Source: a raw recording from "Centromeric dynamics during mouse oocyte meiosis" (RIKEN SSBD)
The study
A collection of confocal time-lapses of mouse oocytes on SUMO, PIAS ligases, Sgo2 and PP2A at centromeres, and on centromeric cohesion.

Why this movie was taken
It is one of several recordings of oocytes expressing mNeonGreen-PIAS1(dn)-CENP-C, collected alongside oocytes expressing mNeonGreen-CENP-C, presumably the control. PIAS1(dn) is the dominant-negative C350S form of this SUMO ligase; CENP-C is a centromere protein, so the fusion is presumably meant to bring it to centromeres. Left panel: fluorescence, with the fusion in green and H2B-mCherry (chromosomes) in magenta, a maximum projection of 10 planes 2.7 µm apart, so depth is lost. Right panel: transmitted light, middle plane only. Field 30 µm, 0.068 µm per pixel. 59 frames about 15 min apart, 0 to 872.7 min; the stage at time 0 is not recorded. Whole-field jumps are probably the microscope re-centring. Images are smoothed, gamma 0.8, with one fixed contrast per channel, so a weak channel can show mostly background; bleaching is uncorrected. One frame is missing and black.

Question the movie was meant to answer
In an oocyte expressing this fusion, where is the green signal, and how do the chromosomes behave over time? (Inferred from the record.)

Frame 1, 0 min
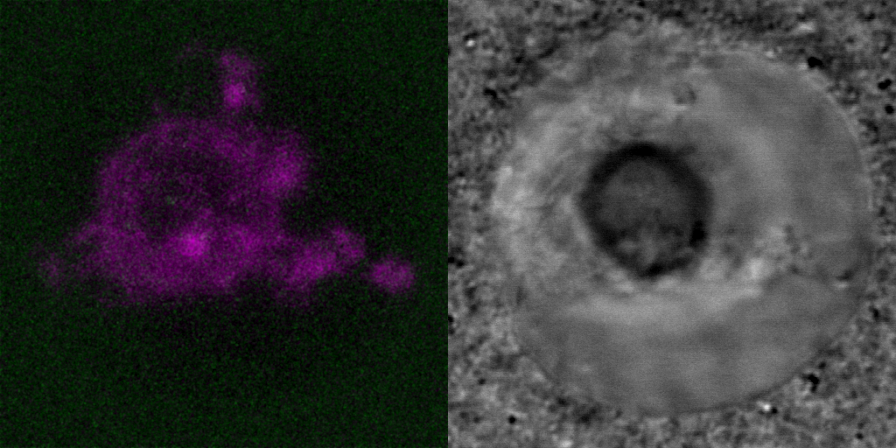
This mouse oocyte is still in meiotic prophase I, and the field is filled mostly by its nucleus, the germinal vesicle. The smooth disc about 24 µm across, bounded by granular cytoplasm, is that nucleus with its envelope intact; the dark sphere of about 9 µm inside it is the nucleolus. H2B-mCherry shows chromatin that is still diffuse, forming a rim around the nucleolus with clumps and strands reaching into the nucleoplasm. The brighter knots are probably chromocentres, where pericentromeric heterochromatin clusters.

When arrest lifts, CDK1 activation normally breaks down the envelope, the chromosomes condense into 20 bivalents, and a spindle assembled without centrosomes gathers and aligns them. Over many hours kinetochores attach, then separase cleaves arm cohesin so homologues part, while Sgo2–PP2A protects centromeric cohesin and keeps sister chromatids paired. SUMO ligases such as PIAS1 may tune centromeric proteins in this process. Fusing catalytically dead PIAS1 to CENP-C should put the inhibitor at centromeres, testing whether local SUMOylation matters there.

No mNeonGreen foci stand out on the chromatin, and the signal is about half as strong inside the nucleus as in the surrounding cytoplasm. A control oocyte expressing mNeonGreen-CENP-C already shows bright centromere foci at this stage. This fusion is therefore either scarcely made yet, the cytoplasmic signal being autofluorescence, or it is held outside the nucleus. Centromeric targeting is not yet shown.

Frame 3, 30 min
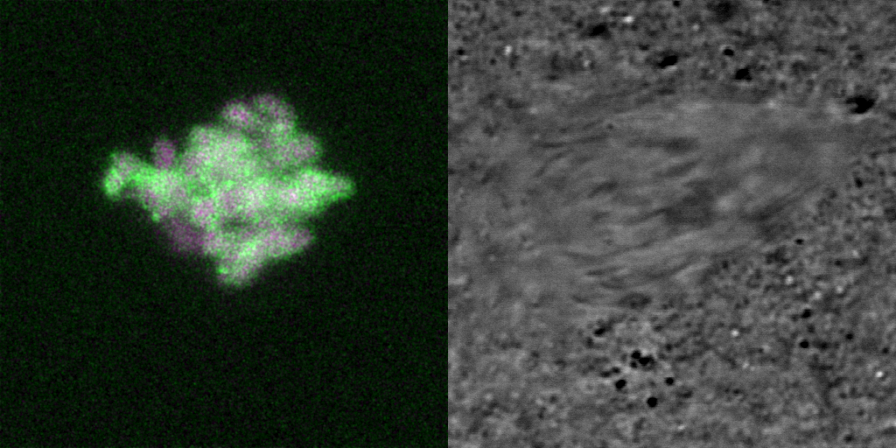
The oocyte has resumed meiosis. The nuclear envelope and nucleolus are gone by 15 min and the chromatin has condensed. One 15-min interval is enough for this: a control oocyte passes from an intact nucleus with a nucleolus to condensed, clumped chromatin in the same step. The striated, granule-free, tapering zone around the chromosomes may be early spindle microtubules, perhaps with folded remnants of the envelope.

Between 15 and 30 min, the bivalents merge into one continuous mass but form no metaphase plate. Pointed extensions at both ends lie roughly along the striations. Poleward pulling on kinetochores is one explanation, but it would be early, because mouse oocytes first build a spherical spindle without poles (PMC12457643).

The fusion now reaches the chromosomes. At 15 min mNeonGreen marks a few discrete foci, plausibly centromeres, over weaker chromatin signal. By 30 min it brightens and coats most of the chromosomes. In another oocyte with the same fusion, chromatin is still unlabelled just after the envelope breaks and is coated one frame later. Loss of the envelope probably lets cytoplasmic protein reach the chromosomes, and new synthesis may add to it. mNeonGreen-CENP-C alone also spreads over chromosome arms at this stage, so the CENP-C part could account for the coat without PIAS1. Inhibition may not yet be strictly centromeric.

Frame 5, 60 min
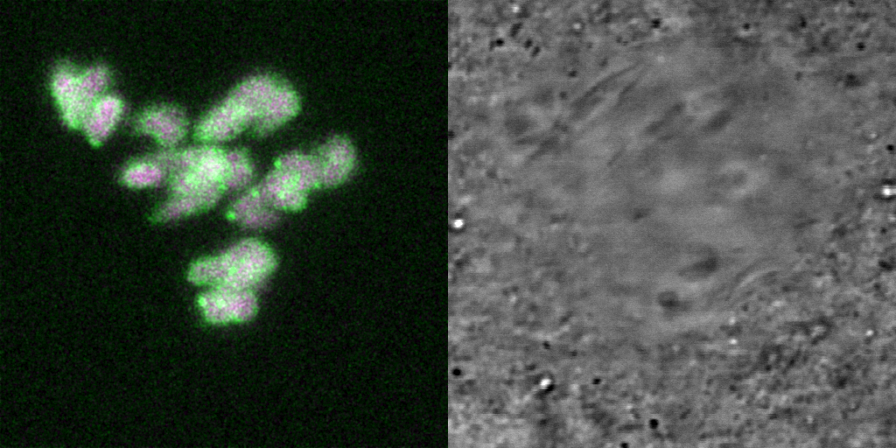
The bivalents are dispersing and becoming separate bodies, as expected in early prometaphase, long before a plate could form. One has come clearly free of the mass by 45 min. By 60 min the mass has broken into separate clusters spanning about 21 µm, one well away from the rest. They do not form two opposed sets, so this is not anaphase.

A control oocyte expressing mNeonGreen-CENP-C also opens from clumps into scattered bivalents after its envelope breaks, so the dispersal alone does not indicate failed attachment or an effect of the fusion. The granule-free zone has become rounder and less evenly striated, consistent with the spherical spindle that mouse oocytes build before they establish two poles (PMC12457643). Overlap in the projection hides whether these are intact bivalents or homologues that have lost cohesion.

The separated chromosomes show the fusion's location better. mNeonGreen coats their surfaces around H2B-rich interiors, with small bright foci at some ends and edges that are plausibly centromeres. This strengthens the view that the inhibitor is not confined to them.

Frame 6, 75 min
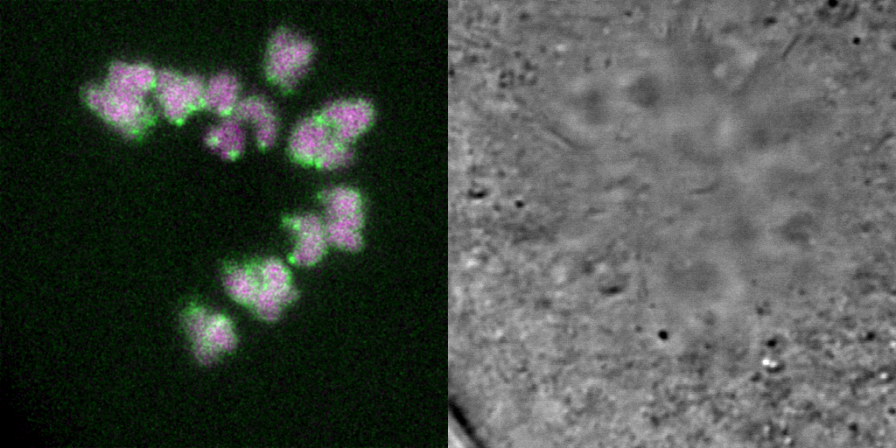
The bivalents have moved out of the middle of the spindle region into an open arc around a chromosome-free centre about 10 µm across. This resembles the prometaphase belt of normal mouse oocytes, where bivalents move along the surface of the forming spindle to the rim of its future equator (PMC12457643). The ring is incomplete, and without labelled microtubules a disorganised spindle remains possible.

Several mNeonGreen foci, probably centromeres, lie on the arc's inner edge, often at chromosome ends, as expected for mouse telocentrics. Kinetochores probably face the spindle microtubules while polar ejection forces push the arms outward.

The fusion's chromatin coat is about a quarter weaker relative to H2B-mCherry than at 60 min, while the foci stay bright and so stand out better. That selectivity points to arm-bound protein being released or degraded, since uniform bleaching or a change in depth would dim the foci as well. mNeonGreen-CENP-C alone loses its arm coat over a similar stage. This strengthens the case for centromeric targeting, but residual arm signal persists.

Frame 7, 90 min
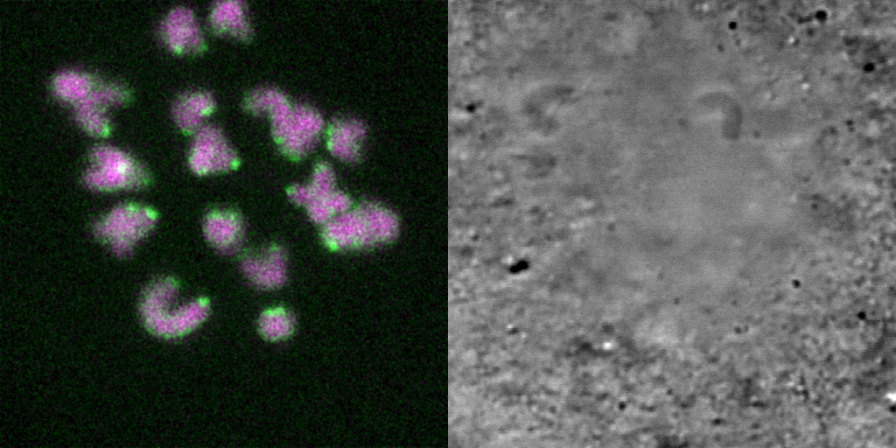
The bivalents have separated further and now occupy the whole granule-free region instead of a single arc, so the oocyte remains in prometaphase without a metaphase plate. About 15 bodies or small groups spread over roughly 23 µm, including several in the formerly empty centre. This weakens the 75-min belt interpretation: they may instead lie on a shell around a ball-shaped spindle, with chromosomes above or below projected into its middle. A disorganised spindle would also fit, and the region shows no clear striation.

The fusion's arm coat has faded further, leaving mNeonGreen in compact foci at chromosome tips and edges. One U-shaped body has signal at both ends, as expected for a bivalent whose telocentric homologues are still joined by a chiasma. That body, and a count well below 40 separate homologues, argue against widespread loss of arm cohesion, though overlap and the field edge limit the count. Most outer foci face inward, consistent with kinetochores engaging a central microtubule mass.

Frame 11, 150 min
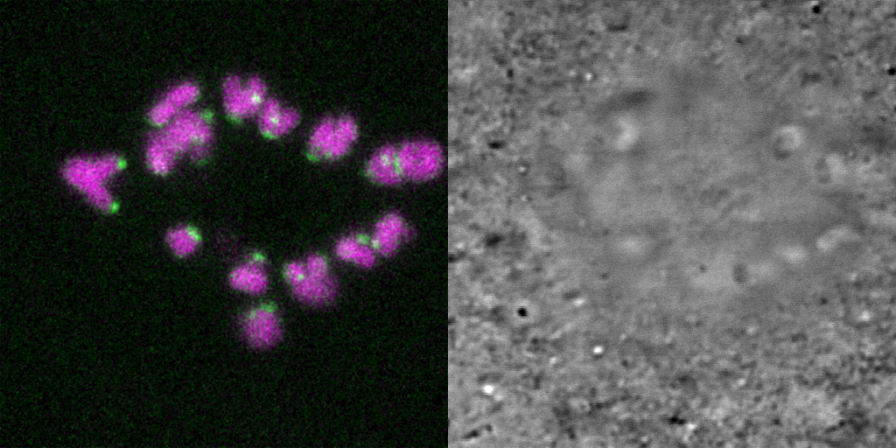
The bivalents have left the middle of the spindle region and now line its outside, so the oocyte is still in prometaphase. By 120 min they form a nearly round ring about 21 µm across. This revives the prometaphase-belt reading doubted at 90 min. By 150 min the ring has stretched into an oval about 26 by 17 µm, with a pointed end.

Tilting a circular belt would narrow it but not lengthen it, so some bivalents have moved outward along the spindle surface. The granule-free zone stays broad, roughly 25 µm or more each way, without a matching change in proportions, so the oval probably reflects bivalents shifting on a still rounded spindle, not elongation of the spindle itself. Bivalents at both ends of the oval suggest they are not confined to an equator.

mNeonGreen foci still mostly face inward, and the arm coat has fallen to about a fifth of its peak relative to H2B-mCherry. A V-shaped bivalent at one end carries a focus on each tip, both pointing toward the spindle. Its homologues therefore appear joined but not yet pulled toward opposite poles. With about 14 bodies or groups, widespread cohesion loss remains unlikely. Control oocytes also pass through an open, scattered arrangement of bivalents, so this stage does not by itself suggest a defect.

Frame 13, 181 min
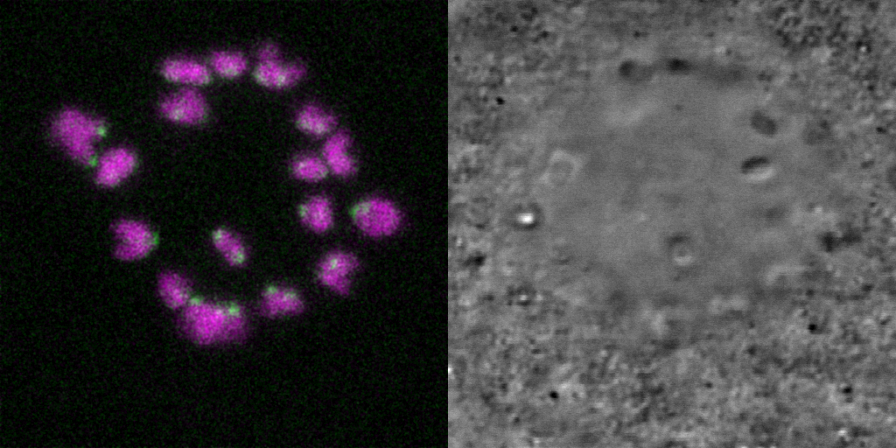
The bivalents remain in a prometaphase ring, which has become rounder and more open instead of closing into a metaphase plate. It goes from the long oval through a diamond to about 24 by 18–20 µm. The granule-free zone beneath is nearly circular, about 24 by 23 µm, without clear striation, consistent with a spindle that has not yet elongated between two poles.

One small bivalent now lies inside the ring with an mNeonGreen focus at each end. Its homologous centromeres therefore point in opposite directions, as in bi-orientation, although attachment and tension are not shown. A matching body in transmitted light suggests it lies near the middle plane, inside the spindle region rather than projected there. Most other foci still face inward, often paired on the same side.

About 17 bodies are now separable, close to the expected 20 bivalents and further evidence against widespread homologue separation. Many fusion foci are dimmer, through protein loss, bleaching or depth.

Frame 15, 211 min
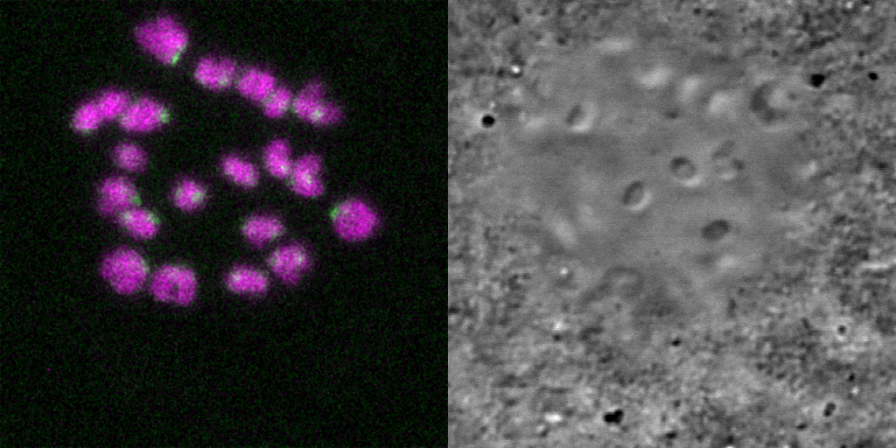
The bivalents are moving from the rim into the spindle region, so the oocyte is still in prometaphase, and the open ring is breaking up without forming a plate. At 196 min one or two bodies sit inside an otherwise recognisable ring. By 211 min several occupy the interior, while the outer bivalents still span about 20 µm. At least three interior bodies have matching ovals in transmitted light, placing them near the middle plane. That argues against a shell seen in projection or simple tilting of a belt. Microtubule attachments are probably drawing them inward, though a disorganised spindle remains possible.

About 20 bodies are now separable, the number expected if homologues remain paired. One outer body has a hole, suggesting a ring bivalent joined by two chiasmata.

At 196 min a U-shaped bivalent carries mNeonGreen at both tips, facing inward. By 211 min most foci are fainter, but some outer ones still face inward. A few interior bodies have weak signal at both ends, suggesting but not proving bi-orientation.

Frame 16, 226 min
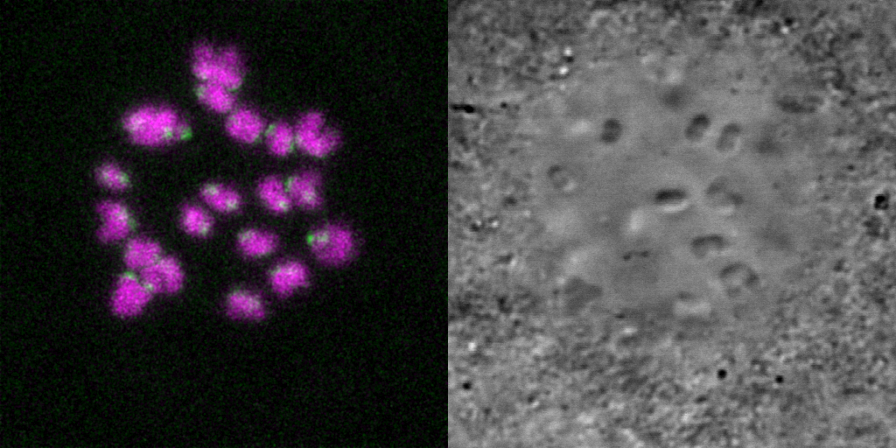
The bivalents are drawing modestly closer together, with the group narrowing from about 22 by 18 to 20 by 17 µm, but they form no plate, so the oocyte remains in prometaphase. Several stay inside the spindle region as others close in around them. More now have matching ovals in transmitted light, including some outer ones, so more lie near the middle plane. That fits inward movement by microtubule attachments, although a small shift in depth would also contribute.

Attachment looks uneven. One inner bivalent carries an mNeonGreen focus at each end, and a small one nearer the rim has foci on opposite sides, both along roughly similar axes, which hints at bi-orientation along a shared spindle axis. Two larger outer bivalents still have their foci together on the inward side.

Several foci are clearer than at 211 min, so the earlier dimming was probably partly depth or orientation, not simply protein loss or bleaching. About 20 bodies remain, though clusters limit the count, with no sign of homologue separation.

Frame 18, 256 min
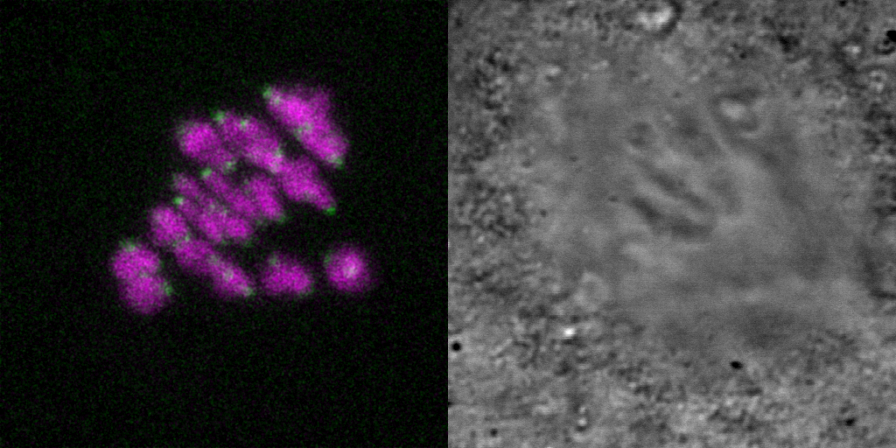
Most bivalents are now bi-oriented and under tension along one shared axis, so the oocyte has moved from scattered prometaphase towards metaphase I. By 241 min the bivalents have crowded together but still point in mixed directions. By 256 min most lie parallel and elongated, several with mNeonGreen foci at opposite ends, and faint striations between the poles run the same way. Kinetochore microtubules are probably pulling homologous centromeres apart while chiasmata, held by arm cohesin, resist. Many bodies now reach roughly 5–7 µm, against about 3 µm for the inner ones at 226 min, though end-to-end overlap and rotation of the spindle towards a side view could add length.

A bipolar spindle therefore exists, which weakens the disorganised-spindle reading. The bivalents form a loose, staggered band about 17 µm long, not a tight plate. Two shorter bodies lag on one poleward side; the rounder has no clear opposed foci, so it may not be bi-oriented. Without two separating sets, this is not anaphase.

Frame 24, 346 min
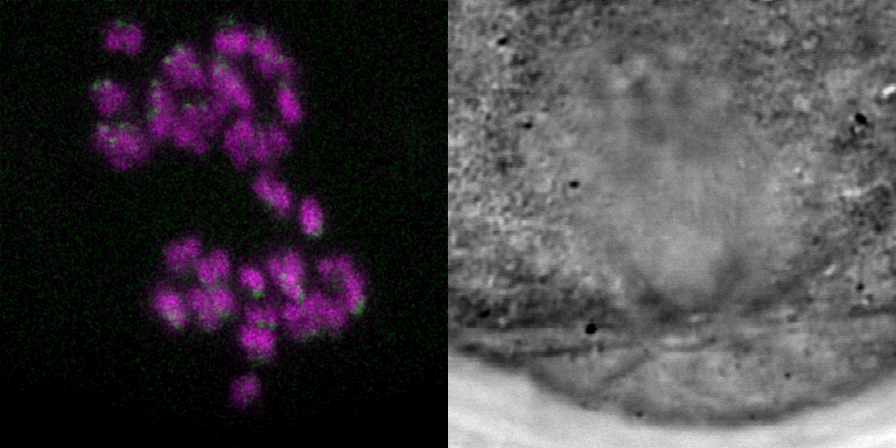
Homologous chromosomes have separated: the oocyte entered anaphase I, most likely between 331 and 346 min. From 271 to 301 min the bivalents stretched further along a clearly striated spindle, with mNeonGreen foci at opposite ends, so chiasmata were still holding against the poleward pull. They remained staggered and never formed a tight plate. By 331 min they look shorter and more spread, perhaps from spindle tilt or early loss of cohesion, and the cortex has come into view, suggesting that the spindle moved towards it.

By 346 min two sets lie about 14 µm apart. APC/C has probably released separase to cleave arm cohesin. Several foci face the nearer pole, consistent with centromeres leading. Two chromosomes lag between the sets and another lies beyond the cortical one, so segregation is uneven, possibly through faulty attachments. Overlap prevents a count or a test of sister cohesion, and the fusion cannot be blamed without the control. The cortex bulges beside one set, probably the start of polar body formation.

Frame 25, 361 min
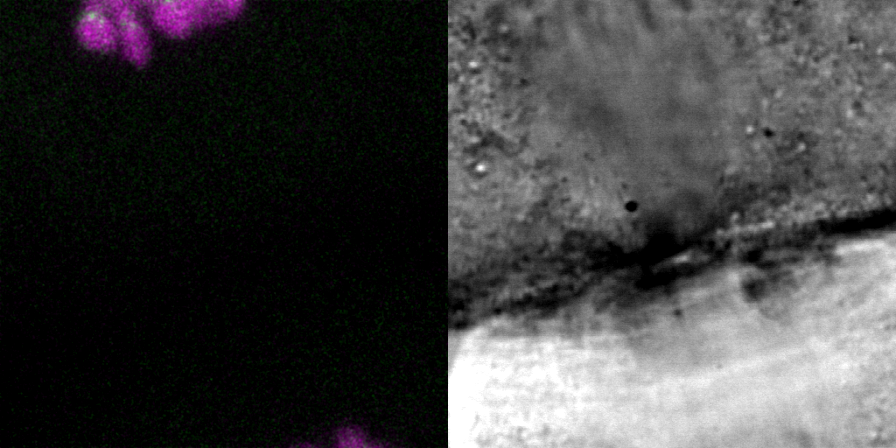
The homologue sets have moved much farther apart, so the oocyte has probably reached late anaphase I and begun extruding its first polar body. The chromatin-free gap has widened from a few micrometres to about 24 µm, more than the 8 µm or so that the field seems to have shifted. Measured against the cortex, the inner set has moved little, while the other now lies beyond the dark oocyte boundary, presumably in a polar body outside the imaged plane. Spindle elongation probably drove this, with cortical protrusion carrying the outer set outward.

The granule-free, faintly striated zone narrows to a dark patch at the cortex, which could be the central spindle meeting the cytokinetic furrow, though a complete cut is not shown.

No chromosome remains in the gap, so the two laggards probably rejoined a set, which weakens my suspicion of lasting faulty attachment. Both sets are cropped, so chromosome numbers cannot be checked. Faint mNeonGreen foci persist on the inner set; none is clear on the outer sliver.

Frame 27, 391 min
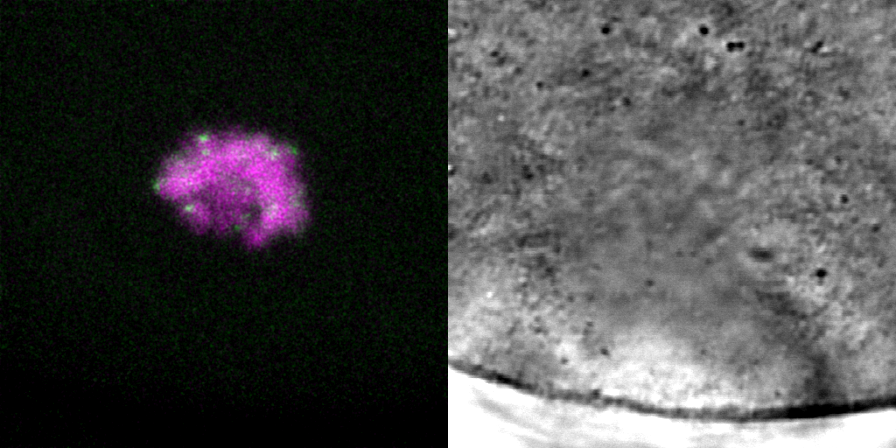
The oocyte's retained chromosomes have gathered into one compact mass, consistent with telophase I and the approach to meiosis II. By 376 min the set forms a ring-like arc about 10 µm wide, with mNeonGreen foci concentrated along its convex, poleward side and chromosome arms trailing toward the cortex. Kinetochores therefore probably led the anaphase movement, pulling centromeres to the pole. By 391 min the arms have merged into a smoother mass.

The fusion is also spreading back over the chromosomes. mNeonGreen on the chromatin has about doubled relative to H2B-mCherry since 346 min, so fewer foci stand out from it. Packing alone would raise both signals together, and other oocytes with this fusion recoat at the same stage. A fall in CDK1 activity as meiosis I ends could favour this binding, though nothing here reports kinase activity.

Mouse oocytes normally pass to meiosis II without rebuilding a nucleus, and none is visible here. The mass still lies roughly 10 µm from the cortex, across a granule-poor zone that may contain spindle remnants. By 391 min the cortex is a smooth curve, with a dark streak still meeting it beside that zone. Cytokinesis may have finished, but the partner set is out of view, so the polar body is unconfirmed. Individual chromosomes and sister cohesion cannot be resolved.

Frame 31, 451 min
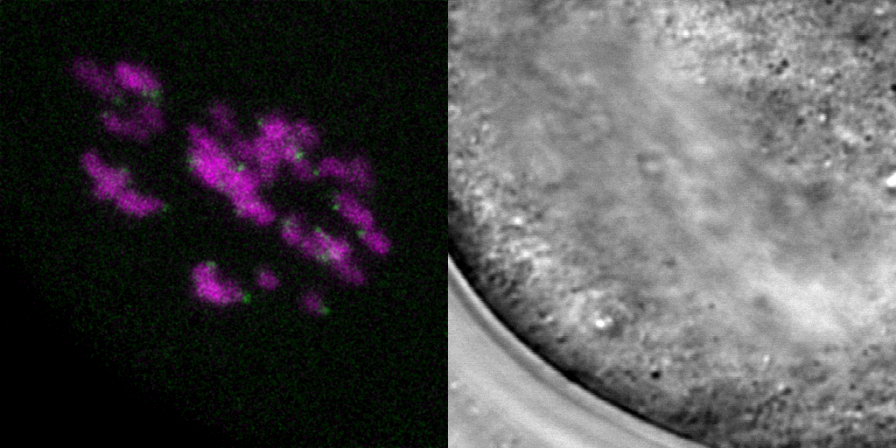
The oocyte has left the compact telophase state and entered meiosis II, probably prometaphase II, but its chromosomes scatter along the new spindle instead of gathering in a plate. The mass holds together until 406 min and loosens into separate bodies about 10–12 µm across by 421 min. It then spreads quickly, to about 19 µm at 436 min and over 20 µm at 451 min. Many bodies now lie parallel to a faintly striated, granule-free zone, implying microtubule pulling along one spindle axis. As the mass opens, the fusion leaves the chromosome arms again and mNeonGreen is mostly back in small foci, as happened in early meiosis I.

Dyads entering meiosis II normally have separate sister kinetochores, but pericentromeric cohesin still ties the sisters together (PMC8629431), which lets them balance at the equator. Several bodies here show one clear mNeonGreen focus, three of them at the same poleward-facing tip. Two bodies only about 1.5 µm across each hold about 1% of the oocyte's H2B signal, whereas 20 dyads would average 5%. These two are probably single chromatids, as expected if Sgo2–PP2A failed to protect centromeric cohesion, although depth can dim a body. Other bodies could still be mono-oriented dyads in an early prometaphase II, and overlap prevents a count. No clean pair of sets separates, so this is not an orderly anaphase II.

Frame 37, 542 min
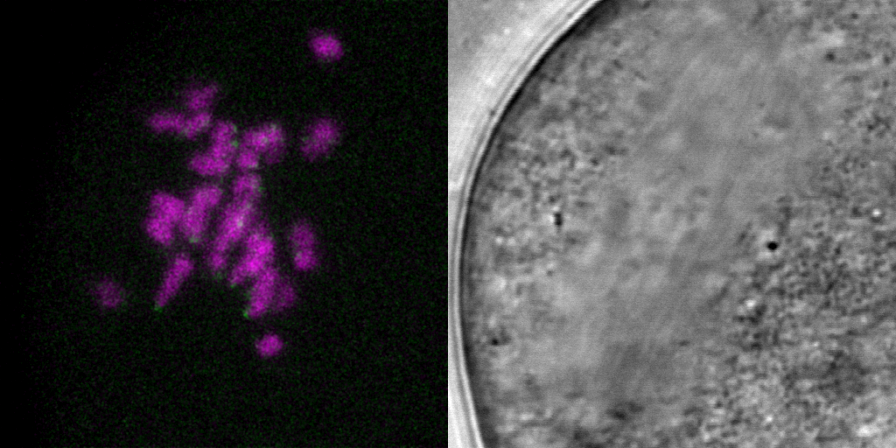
The oocyte has a well-formed meiosis II spindle but fails to hold its chromosomes at the equator, so this looks like prolonged misalignment, not just early prometaphase II. Clear striations run the length of the granule-free zone from 481 min, so a disorganised spindle is an unlikely cause. At 497 min most chromosomes gather in a wedge across the middle, with one body far towards one pole and three towards the other. The group then loosens, and by 542 min spans about 20 µm, with many rods lying along the spindle axis.

Single chromatids would behave this way: with one kinetochore each, they cannot balance between poles and tend to wander. Several small outliers, and a rod about 4 µm long, carry one mNeonGreen focus, the rod's at its poleward tip. This strengthens the case for lost centromeric cohesion, though mono-oriented dyads remain possible and overlap prevents a count. No two sets separate, so anaphase II has not begun.

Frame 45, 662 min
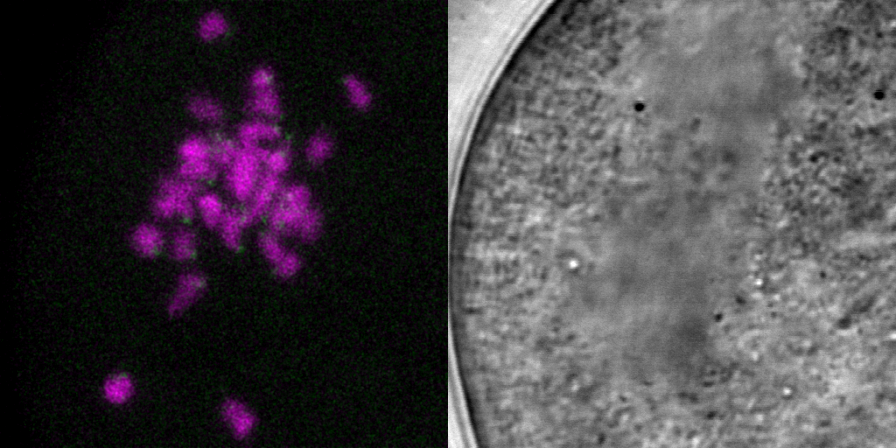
The oocyte remains in meiosis II with chromosomes wandering, more than five hours by the labels after the sets parted. From 587 to 617 min many crowd into a thick central band, so the spindle can still gather some of them, but small bodies stay on both poleward sides and the band loosens again. By 662 min the chromosomes span about 27 µm, and two lie at or beyond one end of the spindle.

Mouse oocytes normally wait at metaphase II because Emi2 blocks APC/C, with aligned dyads held by centromeric cohesin. Persistent scatter without two separating sets fits early cohesion loss better than anaphase II. Most visible mNeonGreen foci are single and faint. Several isolated bodies each hold only about 2% of the oocyte's H2B signal. Twenty dyads would average 5%, and even the smallest mouse chromosome should give a dyad slightly above 2%, so some of these are probably free chromatids, although depth may dim them and overlap prevents a full count. By 647 min striations fade and the rods lose their shared direction, through spindle rotation or disorganisation.

